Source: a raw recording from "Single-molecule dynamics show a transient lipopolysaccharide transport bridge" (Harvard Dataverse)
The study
The authors film single dye-labelled subunits (LptA, B, C, D or E) of the machine that carries LPS from the inner to the outer membrane, in bacteria (inferred to be live Escherichia coli), to follow their motion and, in slower recordings, spot lifetimes. Other recordings involve induced LptC variants or LpxC inhibition.

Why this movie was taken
It is one of many 0.1 s tracking recordings, collected subunit by subunit in untreated cells. Yellow to white is labelled LptC, the inner-membrane-anchored subunit (tag and dye unknown). Blue is cell bodies from one inverted phase-contrast still taken about 33 s earlier and repeated in every frame; it cannot show change and may be offset. TIRF lights only the cell side next to the coverslip. Single panel, 150 frames, 0 to 14.9 s, the start of a 60 s recording; no stimulus. Crop 30.7 µm wide, 0.080 µm per pixel, lightly smoothed, static background subtracted, fixed contrast with the brightest objects saturated, no bleach or drift correction. Spots can vanish by bleaching, blinking or leaving the lit zone; some may be dye on the glass.

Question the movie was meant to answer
Where do LptC spots appear, and how does each behave over time: does it move or stay in place, and how long is it visible?

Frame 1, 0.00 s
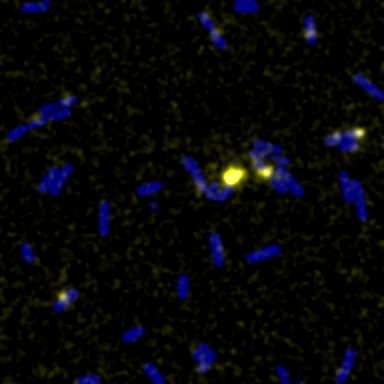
These rod-shaped bacteria, probably *E. coli*, must move newly made LPS from the inner membrane, across the aqueous periplasm, to the cell surface. In other work, the LptB2FG ATPase extracts LPS from the inner membrane and pushes it along a continuous groove formed by LptC, LptA and the outer-membrane translocon LptDE. LptC has a single transmembrane helix and a periplasmic domain that docks onto LptA. An LptC outside a bridge should therefore diffuse in the fluid inner membrane, whereas one linked through LptA to LptDE should be held by the far less mobile outer membrane. Motion can thus hint at assembly state, which this recording is set to probe.

At the start, detectable LptC is sparse: a few cells carry distinct spots, such as one near the end of a clustered cell and one along the flank of an isolated rod, while many cells show little signal above background. Dark cells need not lack LptC, since labelling may be partial and only the coverslip-facing membrane is lit. The brightest, saturated object lies mostly outside the mapped cells and is too large for one molecule; it is probably an aggregate, debris or a displaced, heavily stained cell. One frame cannot separate bridged from diffusing LptC.

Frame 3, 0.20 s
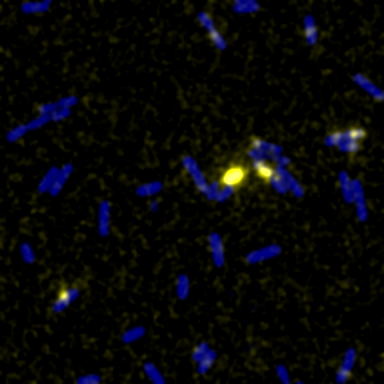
LptC shows two kinds of behaviour over these 0.2 s, although the interval is too short to assign assembly states. On the flank of the isolated rod, and in the central cluster beside the saturated object, its signal stays within about a spot's width in all three frames. This is what LptC held through LptA to outer-membrane LptDE should do, but it is weak evidence. An inner-membrane protein diffusing at a typical 0.1 µm²/s or so would move only about 0.3 µm in this time, roughly one blurred spot width, and several overlapping molecules could hide such steps.

Fainter LptC signals are less persistent. Those along the chained cells fade by 0.1 s, while one appears at the far edge of the central cluster only at 0.2 s. Fast-diffusing molecules that blur within an exposure or leave the lit membrane could produce this, but so could blinking, bleaching or noise. Longer tracks are needed to tell tethered from slowly diffusing LptC.

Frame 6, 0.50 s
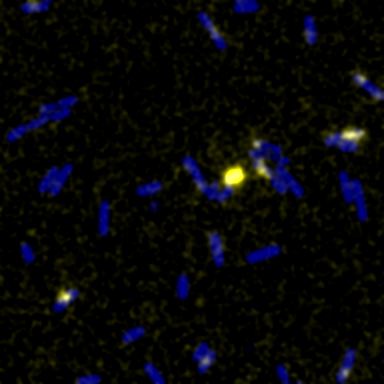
LptC in the clustered cells is now redistributing within the envelope, as expected if some of it diffuses in the inner membrane rather than being held by LptDE. In the right-hand cluster, separate LptC patches along the upper cell give way to one elongated streak by 0.5 s, while the patch on the neighbouring cell is lost after 0.2 s. Beside the saturated object, the compact LptC signal stretches along the cell flank and dims by 0.4 s. This weakens my earlier reading of it as stationary; probably several molecules overlap there and some spread, bleach or leave the lit membrane.

LptC on the isolated rod stays within about a spot's width through 0.5 s, and so does the fainter spot at the far edge of the central cluster, which I had grouped with the transient signals. These are better candidates for bridge-tethered LptC, though slow diffusion remains possible. LptC on the small rod near the top disappears between 0.3 and 0.4 s, so its visible time need not be a bridge lifetime.

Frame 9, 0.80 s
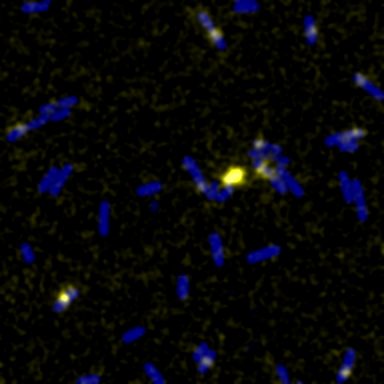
LptC on the isolated rod remains the best candidate for a subunit held by a bridge: its signal stays within about a spot's width through 0.8 s and looks more compact, as if one confined source now dominates. LptC near one pole of the rod at the lower right also holds its place across this interval.

On the upper cell of the right-hand cluster, the LptC streak is still bright at 0.6 s, breaks into patches at 0.7 s, and leaves only weak signal toward one end at 0.8 s. Several molecules probably bleached or diffused out of the lit membrane, so this loss does not measure bridge disassembly.

The far-edge spot of the central cluster nearly vanishes at 0.6 s and returns at about the same place. Calling it continuously present was too strong; a held molecule may have blinked, or a mobile one may have replaced it. LptC also becomes visible partway along the long upper rod and, at 0.8 s, in the end cell of the chain, perhaps by slowing, dye recovery or entry into the lit zone.

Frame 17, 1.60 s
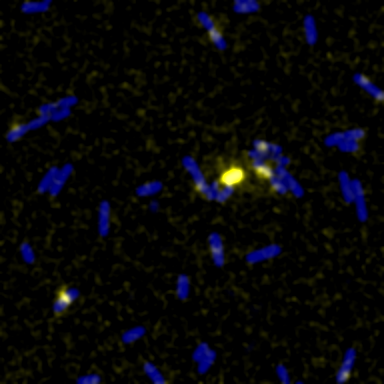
LptC on the isolated rod now shows mobile and confined behaviour within one cell. Its compact signal spreads along the rod at 1.1 s, splits into two neighbouring spots at 1.2 s, and is again dominated by the original site by 1.6 s. My earlier impression of one confined source was too simple: at least two molecules probably contribute, one perhaps held by a bridge to LptDE while another diffuses in the inner membrane.

LptC beside the saturated object becomes compact again and keeps its place from 0.9 to 1.6 s, as does the dimmer polar spot at the lower right. Their persistence favours tethering, though exchange between overlapping molecules could mimic it.

Elsewhere LptC is less settled. In the small bottom cluster its signal shifts between cells or flanks before disappearing by 1.6 s, and the central cluster's far-edge spot fades, then returns slightly inward, which fits movement or replacement better than a blinking, fixed molecule.

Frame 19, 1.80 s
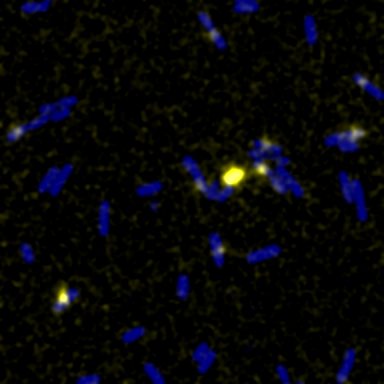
LptC reappears in the upper cell of the right-hand cluster, the cell whose streak was largely lost by 0.8 s. It is nearly dark at 1.6 s, shows LptC along its outer half at 1.7 s, and concentrates it near the outer end at 1.8 s. Recovery within 0.1 s fits molecules diffusing back into the lit membrane or dyes leaving a dark state better than new synthesis, so the earlier loss was probably not all bleaching.

LptC on the isolated rod and midway along the long upper rod stays within about a spot's width, consistent with tethering to LptDE. Beside the saturated object, the LptC patch shortens toward one end, as if one of several overlapping molecules had left or gone dark.

The polar LptC at the lower right, which I considered a tethering candidate, fades sharply by 1.7 s. Bleaching or blinking of a held molecule could explain this, so it does not show bridge release.

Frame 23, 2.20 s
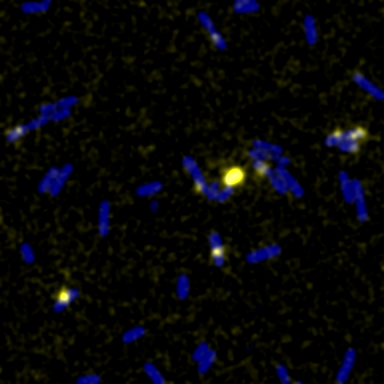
LptC on the short rod below the central cluster gathers again at a midcell site. Its signal lies along one flank at 1.8-1.9 s, concentrates at midcell at 2.0 s and brightens there through 2.2 s. Because LptC already formed a spot within about 0.1 µm of this place at 1.5 s, this is a return rather than a first arrival. A diffusing molecule slowing or docking onto an LptA-LptDE bridge would sharpen this way, because less of its light is smeared within each exposure. A second molecule entering the lit zone or recovering from a dark state would also fit, and three frames of confinement are too few to call it capture.

In the right-hand cluster, LptC appears on the lower cell at 1.9 s, brightens by 2.1 s, then dims, while a spot emerges at the inner part of the upper cell by 2.2 s. These separate sites suggest several molecules rather than one travelling between cells. LptC beside the saturated object holds its place but dims at 2.2 s, and the central cluster's far-edge signal is lost. The lower-left isolated rod keeps its confined LptC, still consistent with tethering.

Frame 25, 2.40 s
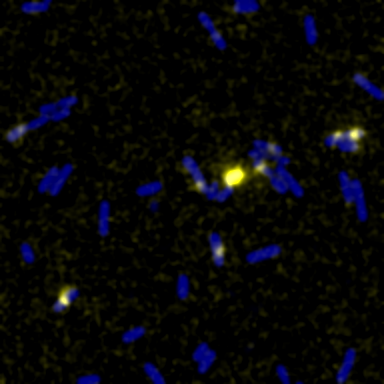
LptC on the short rod below the central cluster does not stay confined. It remains a compact midcell spot at 2.3 s, then dims and stretches along one flank by 2.4 s. That weakens the docking reading: a brief slowdown, or a mobile molecule overlapping a held one, now fits at least as well as stable capture by LptA-LptDE. On the lower-left isolated rod, LptC also elongates along the cell at 2.4 s after staying compact through 2.3 s, as it did near 1.1 s, again suggesting a mobile molecule beside a more confined one.

In the upper cell of the right-hand cluster, two outer LptC patches give way to one brighter spot while the inner spot persists. Molecules may have converged by diffusion, or one dye darkened as another brightened; this is not evidence of complex assembly.

LptC along the long upper rod, previously a tethering candidate, fades by 2.4 s, and polar LptC on the upper-right rod peaks only at 2.3 s. Neither visible time measures bridge lifetime.

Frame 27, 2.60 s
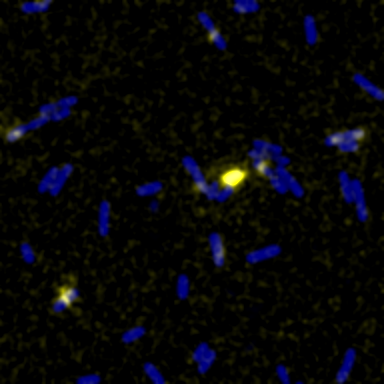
LptC in the right-hand cluster keeps redistributing, as expected for subunits free in the inner membrane. In the upper cell, its inner spot blurs into a faint streak at 2.5 s while the outer signal broadens, and by 2.6 s the outer signal has dimmed and a compact inner spot is back, closer to the pole. Diffusion of several molecules explains this better than fixed bridges, though blinking may contribute.

On the short rod, LptC spreads along the flank at 2.5 s and is dimmer by 2.6 s, when its faint signal lies about 0.4 µm nearer the lower pole. Dimming together with displacement further weakens the capture reading: a molecule that has resumed diffusing fits, though a bleached spot beside a second, fainter molecule cannot be excluded. In the chain's end cell, LptC shifts roughly half a micrometre toward the outer pole and sharpens, perhaps by slowing there.

LptC midway along the long upper rod returns near its earlier site by 2.6 s, so its fading at 2.4 s was not permanent loss: a held molecule may have blinked, or a mobile one returned. LptC at the central cluster's edge facing the saturated object keeps its place, still compatible with tethering.

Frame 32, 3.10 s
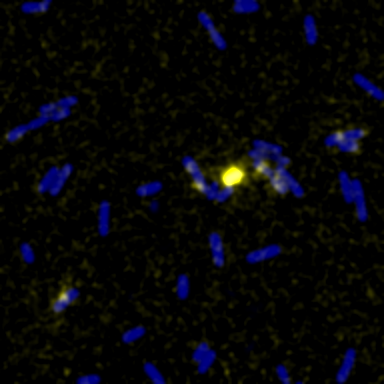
LptC on the short rod now travels. Its signal shifts step by step from just below midcell at 2.7 s to the lower pole at 3.0 s, about 0.6 µm, then fades. That is what a subunit free in the inner membrane would do, not one held by a bridge.

LptC in the lower cells of the central cluster also looks mobile, while LptC at the cluster edge facing the saturated object remains confined. The lower cells have little signal until a diffuse patch appears at 2.9 s; it sharpens near the outer end at 3.0 s and spreads along the flank by 3.1 s. Such rapid reshaping fits inner-membrane diffusion of one or more molecules better than stable LptDE bridges. The edge signal holds its place throughout but dims after 2.8 s, so it still fits tethering, with some dyes perhaps bleaching.

LptC on the lower-left isolated rod extends toward one pole from 2.9 s as its main spot dims, again hinting at mixed mobility. Midway along the long upper rod, LptC stays put until 2.9 s, then disappears; bleaching, blinking and departure remain indistinguishable.

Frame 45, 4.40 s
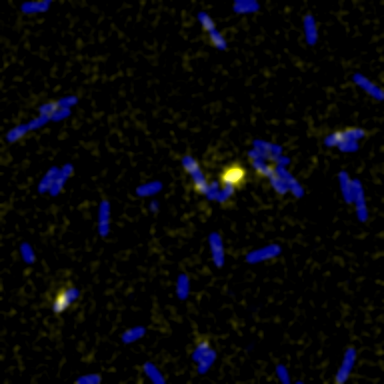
LptC on the upper flank of the chained cells now gives one of the clearer cases of confinement: it appears by 3.3 s, stays within about 0.05 µm of one site through 4.3 s, then fades at 4.4 s. A molecule diffusing at 0.1 µm²/s would typically move about 0.6 µm in that time, so tethering through LptA to LptDE is plausible. Its loss could still be bleaching or blinking.

Elsewhere, LptC stays are briefer. In the right-hand cluster, it sharpens on the lower cell at 3.5 s but is gone by 3.8 s. On the short rod, LptC revisits the lower pole at 3.4-3.5 s and 3.8-4.0 s, then disappears, so repeated visits or blinking fit better than one lasting capture.

The lower-left rod separates its two kinds of LptC. From 3.2 to 4.1 s only a dimmer spot remains, fixed within about a tenth of a micrometre at the original site. From 4.2 s a brighter signal appears about 0.3 µm nearer one pole, so a second molecule has probably slowed, arrived or recovered beside the held one. The dimming at 3.2 s therefore was not loss of the confined subunit. At the central cluster's edge, LptC keeps its place but dims by 4.2-4.4 s.

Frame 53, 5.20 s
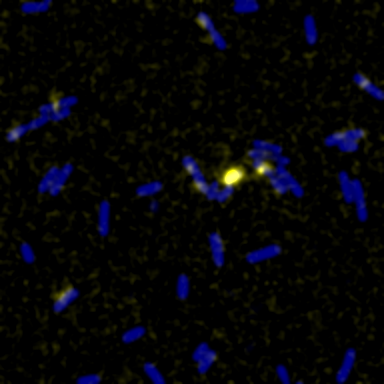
LptC at the central cluster's edge recovers during this interval, so its earlier dimming cannot all have been bleaching. Its signal is weak at 4.5 s, is compact and bright from 4.6 s, and stays within about 0.2 µm through 5.2 s. Dye recovery in held molecules or mobile LptC joining a confined pool would fit. Local recruitment into bridges is possible but not shown.

On the chained cells' upper flank, LptC reappears at 5.0-5.2 s, but about 0.3 µm from the site it held until 4.3 s. A different molecule, or the same one after moving, explains this better than a fixed molecule recovering from a blink.

LptC on the upper-right rod marks one pole from 4.5 to 4.8 s, but the opposite half by 5.1 s. Separate molecules explain this more easily than one membrane protein crossing well over a micrometre so quickly.

On the lower-left rod, LptC nearer the pole dims after 4.5 s and is still visible toward that pole at 5.0 s, while the original site keeps signal; right-hand-cluster LptC shifts outward along its cell and fades. Both suggest continuing mobility.

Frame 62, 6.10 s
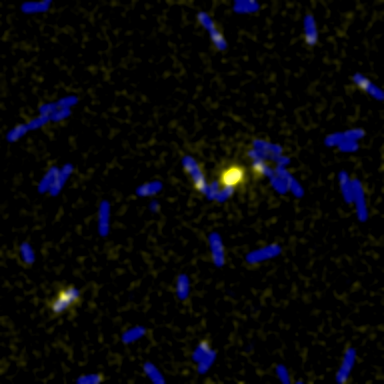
LptC at the central cluster's edge now behaves less like a single anchored subunit. It stays compact until 5.4 s, broadens into a streak by 5.6 s, is dim at 5.8-6.0 s, then re-forms about 0.3 µm from its 5.2 s position. My tethering reading is weakened: mobile molecules overlapping a more confined one, or exchange between nearby sites, fit better.

On the lower-left rod, LptC brightens along the flank by 5.4 s, resolves into separate spots at 5.5-5.6 s, then concentrates near midcell by 6.1 s with weaker signal toward one pole. The main spot is back on its original site, so mobile molecules are probably passing a held one.

LptC in the long cell of the bent chain deserves attention as a confinement candidate. It has been detectable in every frame since the start, its position varying by only about 0.1-0.2 µm, and it brightens over this interval. A molecule diffusing at 0.1 µm²/s would typically move about 1.5 µm in 6 s, so something holds LptC here, but the rise in brightness means probably more than one molecule. At one pole of the small top rod, LptC shifts about 0.4 µm at 5.6-5.8 s and then stays put to 6.1 s, too briefly to separate a bridge from slow diffusion at a pole. The chained cells' upper-flank LptC is almost gone by 5.4 s, favouring a brief visit, although bleaching remains possible.

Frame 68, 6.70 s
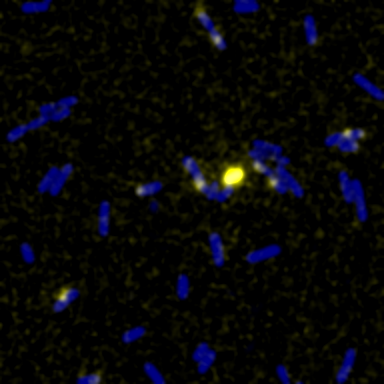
LptC in the bent chain is now a strong tethering candidate: its centre stays within about a spot's width through 6.7 s, as it has since the start, although free diffusion at 0.1 µm²/s would typically carry a molecule about 1.6 µm in that time. At 6.5 s its signal splits for one frame into two peaks about 0.6 µm apart along the cell, so a mobile molecule probably overlaps the held one. Polar LptC on the small top rod also persists until 6.6 s, then is lost within 0.1 s; such abrupt loss suits bleaching or blinking, though departure is possible.

At the central cluster's edge, LptC dims by 6.4 s while another spot emerges about 2 µm away in the lower cells and stays there. Both sites are visible together, so separate molecules fit better than one jumping between them. LptC on the lower-left rod loses its polar signal early and contracts to one site, which dims by 6.7 s, as if a mobile molecule had left a confined one.

LptC in the right-hand cluster goes from nearly dark to several spots by 6.7 s, probably through re-entry, slowing or dye recovery.

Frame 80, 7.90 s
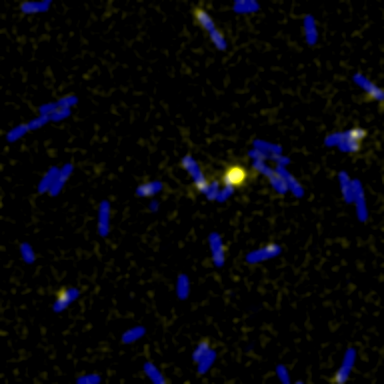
LptC in the right-hand cluster shows a held-then-moving pattern. One spot partway along the upper cell keeps its place from 6.7 to 7.1 s, shifts about 0.6 µm outward by 7.3 s, then remains near the new place to 7.9 s, while a separate spot at the outer end fades. A subunit leaving one confined state and entering another would look like this, but several molecules are present and one could darken as another brightens.

LptC in the bent chain keeps the site it has occupied since the start, though dimmer than at 6.1 s, as if one of several dyes there had bleached or left. Its persistence still favours tethering to LptDE.

LptC in the lower cells of the central cluster, which had seemed settled, is lost by 6.9 s, leaving its stay too short to imply a bridge. On the small rod left of the bent chain, LptC goes from the pole toward midcell, about 0.5 µm, as a mobile subunit could.

Lower-left LptC is dim at 6.8-6.9 s, then becomes compact at its old site by 7.5 s, supporting a held molecule that mobile ones visit.

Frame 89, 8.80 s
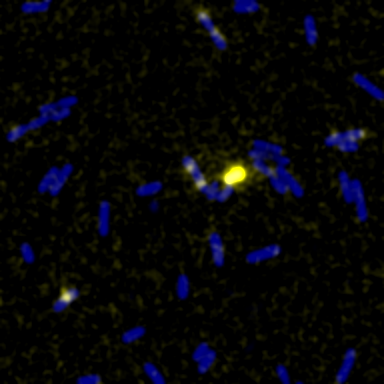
LptC in the bent chain now shows two localized sites within one cell. The original site keeps its signal through 8.8 s, as it has since the start, so holding by LptDE remains a good explanation. A second LptC spot, only faint before, sharpens by 8.4 s about 1.7 µm away, toward the other pole, while the first remains. They must be separate molecules; the newcomer probably slowed, arrived or recovered from a dark state, and 0.4 s is too short to call it captured.

LptC in the right-hand cluster loses its strong outer-end signal after 8.3 s, leaving weaker patches along the upper cell by 8.8 s, consistent with partial bleaching and continued diffusion. On the small rod left of the bent chain, LptC shifts slightly back toward the pole by 8.4 s, then disappears. Lower-left LptC stretches along its cell at 8.4 s, then re-forms about 0.3 µm from its 7.9 s site, again indicating a mobile molecule overlapping the held one.

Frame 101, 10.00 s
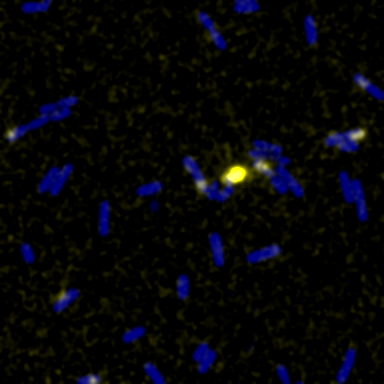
LptC on the lower-left rod now shows its held and mobile molecules side by side. One spot keeps the original flank site in every frame, while a second lies about 1 µm away toward one pole at 8.9-9.2 s and again at 9.4-9.8 s. By 10.0 s only the held site remains; the second molecule probably bleached, blinked or left the lit membrane.

LptC at the original bent-chain site remains a strong tethering candidate, still within about a spot's width of where it was at the start; replacement by successive molecules is not excluded. The second LptC site in that cell is less steady, weakening at 9.2-9.4 s, recovering at 9.6 s and dimming again, so blinking or a mobile molecule fits better than firm capture.

In the right-hand cluster, LptC spreads along the upper cell at 9.6-9.8 s, then concentrates near its outer end, again suggesting diffusion. At the central cluster's edge, LptC is visible until 9.4 s, disappears, and returns from 9.8 s about 0.7 µm away. A different or mobile molecule explains this better than one bridge whose dye blinked.

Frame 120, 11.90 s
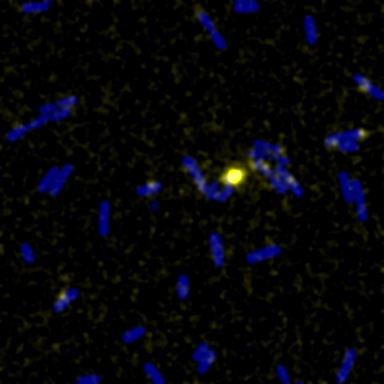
LptC at the outer pole of the right-hand cluster's upper cell now behaves as if it has been captured. The streak of 10.0 s condenses into a bright polar spot by 10.3 s, which stays within about 0.04 µm of one position through 11.9 s while dimming late. A mobile molecule may have stopped there and been held through LptA to LptDE, but the pole itself restricts diffusion and several molecules could contribute. Weaker LptC comes and goes at the cell's other end.

At the central cluster's edge, LptC that returned near 10.0 s settles at one site and keeps it through 11.9 s, with a weaker spot beside it near the end, so it becomes a tethering candidate too. LptC also occupies the cluster's opposite side at 11.0-11.6 s and appears along the lower cells from 11.6 s, including a spot in the outermost lower cell that stays put from 11.7 s. Since these signals coexist, they must come from separate molecules.

LptC at the original bent-chain site stays local, then weakens after 11.3 s to a faint streak by 11.9 s. Bleaching or blinking of a tethered subunit would fit, as would departure. The lower-left rod keeps one steady spot at its held site throughout.

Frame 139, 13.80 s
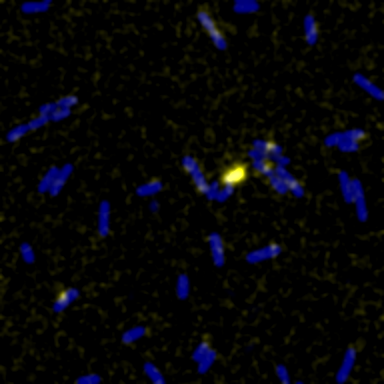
LptC in the outermost lower cell of the central cluster is held and then begins to move. It stays within about 0.06 µm of one site along the flank from 11.9 to 13.5 s, when free diffusion at 0.1 µm²/s would typically carry it about 0.8 µm; from 13.6 s it shifts toward the outer pole, about 0.4 µm by 13.8 s. Because one faint-to-moderate spot can be followed in every frame, a single LptC leaving a tethered state is the simplest reading, although replacement by another molecule is not excluded.

On the lower-left rod, LptC keeps its site to within about 0.04 µm from 12.0 to 13.8 s, as tightly as an anchored subunit would. At the central cluster's edge, one spot also keeps its place, with a brief companion under a micrometre away near 12.8 s. LptC brightens on the cluster's far side by 13.8 s while these persist, so different molecules contribute.

LptC at the right-hand cluster's outer pole drops after 12.1 s and remains only as diffuse signal, ending its confinement. Near one pole of the lower-right rod, LptC flickers at nearly one place from 12.6 to 13.7 s, then disappears; bleaching, blinking or departure could end this visit. Weak LptC persists near the original bent-chain site, so the 11.9 s dimming was not clearly a final loss.

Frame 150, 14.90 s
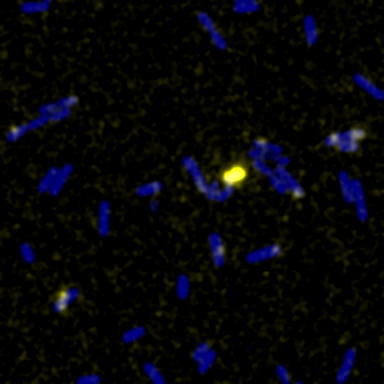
LptC in the outermost lower cell of the central cluster, held until 13.5 s, now moves along the membrane toward the outer pole. Its spot is about 0.7 µm from the held site at 13.9 s and 1.0 µm at 14.2 s, and ends 1.2 µm away at 14.9 s. Its spread since 13.6 s corresponds to roughly 0.1 µm²/s, close to free inner-membrane proteins in other work (PMC4276291). Release from an LptA-LptDE bridge would do this, but a second molecule taking over is not excluded. After 14.2 s it wanders only about 0.3 µm, where the pole limits movement.

LptC at the cluster's edge keeps its site until about 14.6 s and is lost by 14.9 s, while LptC on the far side vanishes, returns at 14.4 s and reappears further along, favouring mobile or successive molecules there.

Lower-left LptC resolves into two sites by 14.9 s, the steady one and another about 0.9 µm away nearer a pole, so at least two molecules contribute. The right-hand cluster likewise ends with bright LptC at both ends of its upper cell, nearly 2 µm apart.

Over these 15 s, LptC behaves like a mixed population, some confined as bridges would predict and some mobile. Bleaching and blinking keep visible times from measuring bridge lifetimes.

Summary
*E. coli*-like cells must carry LPS across the periplasm. In other work, the LptB2FG ATPase pushes it along a bridge of LptC, LptA and outer-membrane LptDE. LptC outside a bridge should diffuse in the inner membrane, while bridged LptC should be nearly still, just as another inner-membrane protein, TolA, slows when a colicin links it to the outer membrane (PMC5852019).

Here LptC behaves as a mixed population. Two sites, on the flank of the lower-left rod and in the long cell of the bent chain, carry LptC throughout the 15 s. The lower-left site stays within about 0.04 µm late in the movie (12.0-14.9 s) while other LptC comes and goes beside it (1.2, 5.5, 9.6 s). The bent-chain site brightens and then dims, so several molecules probably share it. LptC in the right-hand cluster repeatedly spreads, fades and re-forms, but is held at the outer pole from about 10.2 to 12.1 s. In the central cluster's outermost lower cell, one spot is held from 11.7 to 13.5 s, then moves 1.2 µm toward the pole by 14.9 s. With no stimulus, these changes probably reflect steady-state behaviour.

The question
The movie answers this partly. LptC spots appear on cell flanks, poles and ends, with no single preferred place, and always on or beside mapped cells apart from the saturated object. Of spots that could be followed for at least 0.6 s, about half of the 0.6 s windows show no more movement than 0.08 µm about their mean; the rest are visibly mobile. In a companion LptD recording every such window is that still, as expected in the outer membrane, whereas in two other LptC recordings only about a fifth are. The held fraction thus varies between fields and favours bright, slow molecules that can be followed. Visible stays range from about 0.1 s to the whole 15 s at a site, but bleaching, blinking, overlap and replacement prevent reading them as bridge lifetimes. Confinement is consistent with tethering, but no bridge partner was imaged together with LptC here.

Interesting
1. One LptC appears to change from held to mobile (central cluster, 11.7-14.9 s), and once moving it spreads at about 0.1 µm²/s. This could be release from a bridge. Confidence: moderate for the change, low for the cause, since a second molecule could take over. Test: sparser labelling, longer-lived dyes and a docking-defective LptC.

2. Two sites stay occupied for the entire recording. They could be stable bridges, clustered LptDE shared by several LptC, or aggregated or surface-stuck label; the lower-left site lies at the very edge of its outline. Confidence: high for occupancy, low for cause. Test: co-image LptD, and track LptC after LptA depletion.

3. Cells differ in detectable LptC. Nine of 24 mapped cells or clusters, including the paired rods at left, never show a clear spot in 15 s, while the lower-left rod is labelled in every frame. Expression, dye entry or contact with the lit zone could differ. Confidence: high for the difference, low for biology. Test: measure total LptC per cell with a fluorescent-protein fusion and compare epifluorescence with TIRF.

